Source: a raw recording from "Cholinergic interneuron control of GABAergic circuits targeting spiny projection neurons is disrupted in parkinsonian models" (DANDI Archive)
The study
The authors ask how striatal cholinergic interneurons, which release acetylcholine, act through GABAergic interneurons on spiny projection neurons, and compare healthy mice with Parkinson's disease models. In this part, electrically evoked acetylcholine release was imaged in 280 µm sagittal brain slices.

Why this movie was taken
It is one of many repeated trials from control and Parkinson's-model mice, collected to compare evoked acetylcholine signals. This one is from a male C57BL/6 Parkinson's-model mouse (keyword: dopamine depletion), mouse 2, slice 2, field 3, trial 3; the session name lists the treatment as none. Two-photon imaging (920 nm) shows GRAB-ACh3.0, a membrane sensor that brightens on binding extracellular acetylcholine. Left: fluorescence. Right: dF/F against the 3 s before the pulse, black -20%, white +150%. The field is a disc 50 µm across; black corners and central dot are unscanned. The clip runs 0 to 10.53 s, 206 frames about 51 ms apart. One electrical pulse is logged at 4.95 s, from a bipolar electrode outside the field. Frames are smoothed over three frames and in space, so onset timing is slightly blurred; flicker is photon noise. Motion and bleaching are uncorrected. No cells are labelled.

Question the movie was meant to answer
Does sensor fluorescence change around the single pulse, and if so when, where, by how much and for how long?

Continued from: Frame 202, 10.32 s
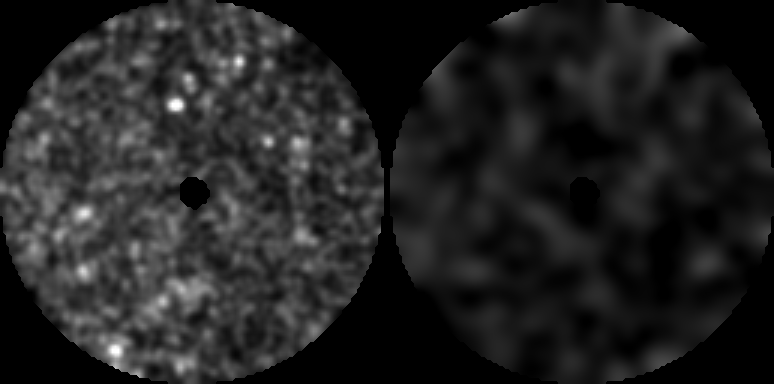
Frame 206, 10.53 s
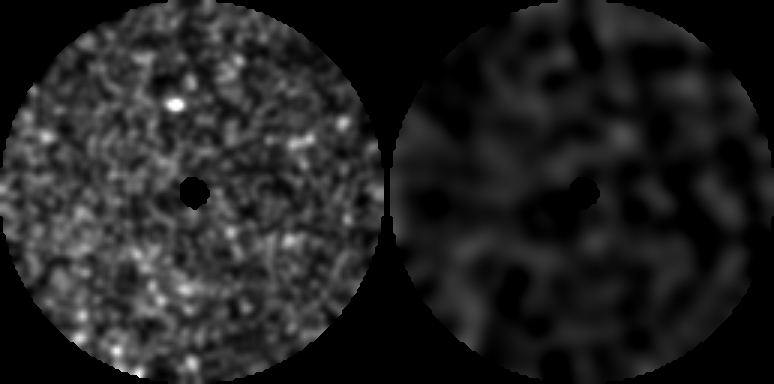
The neuropil ends the trial at rest, with no new acetylcholine release that can be told from noise in these last 0.2 s. The GRAB-ACh3.0 field average stands at about -5 to -6%, the low end of the slow decline, so the cholinergic axons show no synchronous discharge about 5.6 s after the pulse.

Above and right of the centre, a patch stands out again at 10.53 s, but it was not distinct at 10.48 s, and other patches and dark gaps sharpen across the disc at the same moment. The last frame has no later image to average with, so extra photon noise is the likelier cause. Repeated sparse release near the suspected cell body or dendrite remains possible.

The spot above the centre persists, while the left-hand one fades into the surrounding grain. With dF/F there not raised and the final frame noisier, this is weak evidence of any change in the membrane or in acetylcholine.

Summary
Striatal cholinergic axons release acetylcholine into the neuropil. It acts on muscarinic receptors and on nicotinic receptors of GABAergic interneurons that inhibit spiny projection neurons, until cholinesterase and diffusion clear it. Here GRAB-ACh3.0 reports that extracellular acetylcholine, not the downstream inhibition.

From 0 to 4.83 s the tissue stayed at rest. Brief local patches of dF/F lasted about as long as one noisy image spread by the smoothing, so any spontaneous release was too sparse, small or steady to detect. Underneath, the field average sank from about 8 to 9% in the first 0.4 s to about -2 to -3% before the pulse and about -5 to -6% at the end. Control recordings show a similar early settling, so bleaching is the likeliest cause. With the logged pulse at 4.95 s, acetylcholine rose across most of the disc almost together. This probably means many axonal release sites were driven at once, since diffusion from one source would be too slow. Binding peaked near 5.03 s, fell below half by 5.24 s and came within a couple of points of the pre-pulse level about 0.9 s after the pulse. In other striatal slices, blocking cholinesterase prolongs this kind of signal [PMC13449880], so clearance as well as sensor unbinding probably shapes the tail. From 6.32 to 10.53 s no second wave appeared.

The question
Yes: fluorescence rises clearly around the single pulse. The onset lies at about 4.95 s: the 4.93 s image probably spans the pulse, and smoothing spreads a trace of the rise back to 4.88 s. Field-average dF/F is about 18% at 4.93 s, 40% at 4.98 s and peaks at about 48% near 5.03 s, about 50 points above the level just before the pulse, with patches near 90% on the left. The response covers most of the disc; at the peak the left half averages about 56% and the right about 39%. The centre's early lead also occurs in the other recordings and is probably scan order. The signal halves about every 0.18 s: about 22% at 5.24 s, 9% at 5.39 s, 4% at 5.60 s and around zero by 5.86 s. The movie answers whether, when and for how long clearly, but exact onset and spatial pattern only partly. One trial cannot show an effect of dopamine depletion: two control trials peaked about 19 and 75 points above their pre-pulse level and three other model trials about 49 to 83, all with similar half-times (0.14 to 0.19 s).

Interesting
1. Acetylcholine binding was stronger on the left from 4.98 to 5.39 s, while both halves decayed at the same rate. This could reflect denser or better-recruited axons, or more non-sensor background on the right. Clearance is unlikely to differ. I am fairly sure of the difference, unsure of its cause. Averaging trials, moving the electrode and applying saturating acetylcholine would separate these.

2. The fixed bright spot above the centre stayed near zero dF/F while the surrounding neuropil reached about 45% (4.98 to 5.24 s); another fixed spot at the left rose about 80%. The first is probably autofluorescent material or sensor inaccessible to acetylcholine. I am confident it responds poorly, less so about its identity. Emission spectra, sensor-free tissue and saturating acetylcholine would test this.

3. No convincing pause followed the transient. A dip and return of about 3 points at 6.3 to 6.8 s is no larger than the wobble before the pulse, and readings below zero continue the earlier decline. Two control trials also lack a clear dip, so its absence cannot be put down to dopamine loss; acetylcholine tone may be too low to reveal a pause. My confidence is low. Averaged, bleach-corrected control and depleted trials, paired with cell-attached recording and a muscarinic antagonist to define the sensor's zero, would test it.

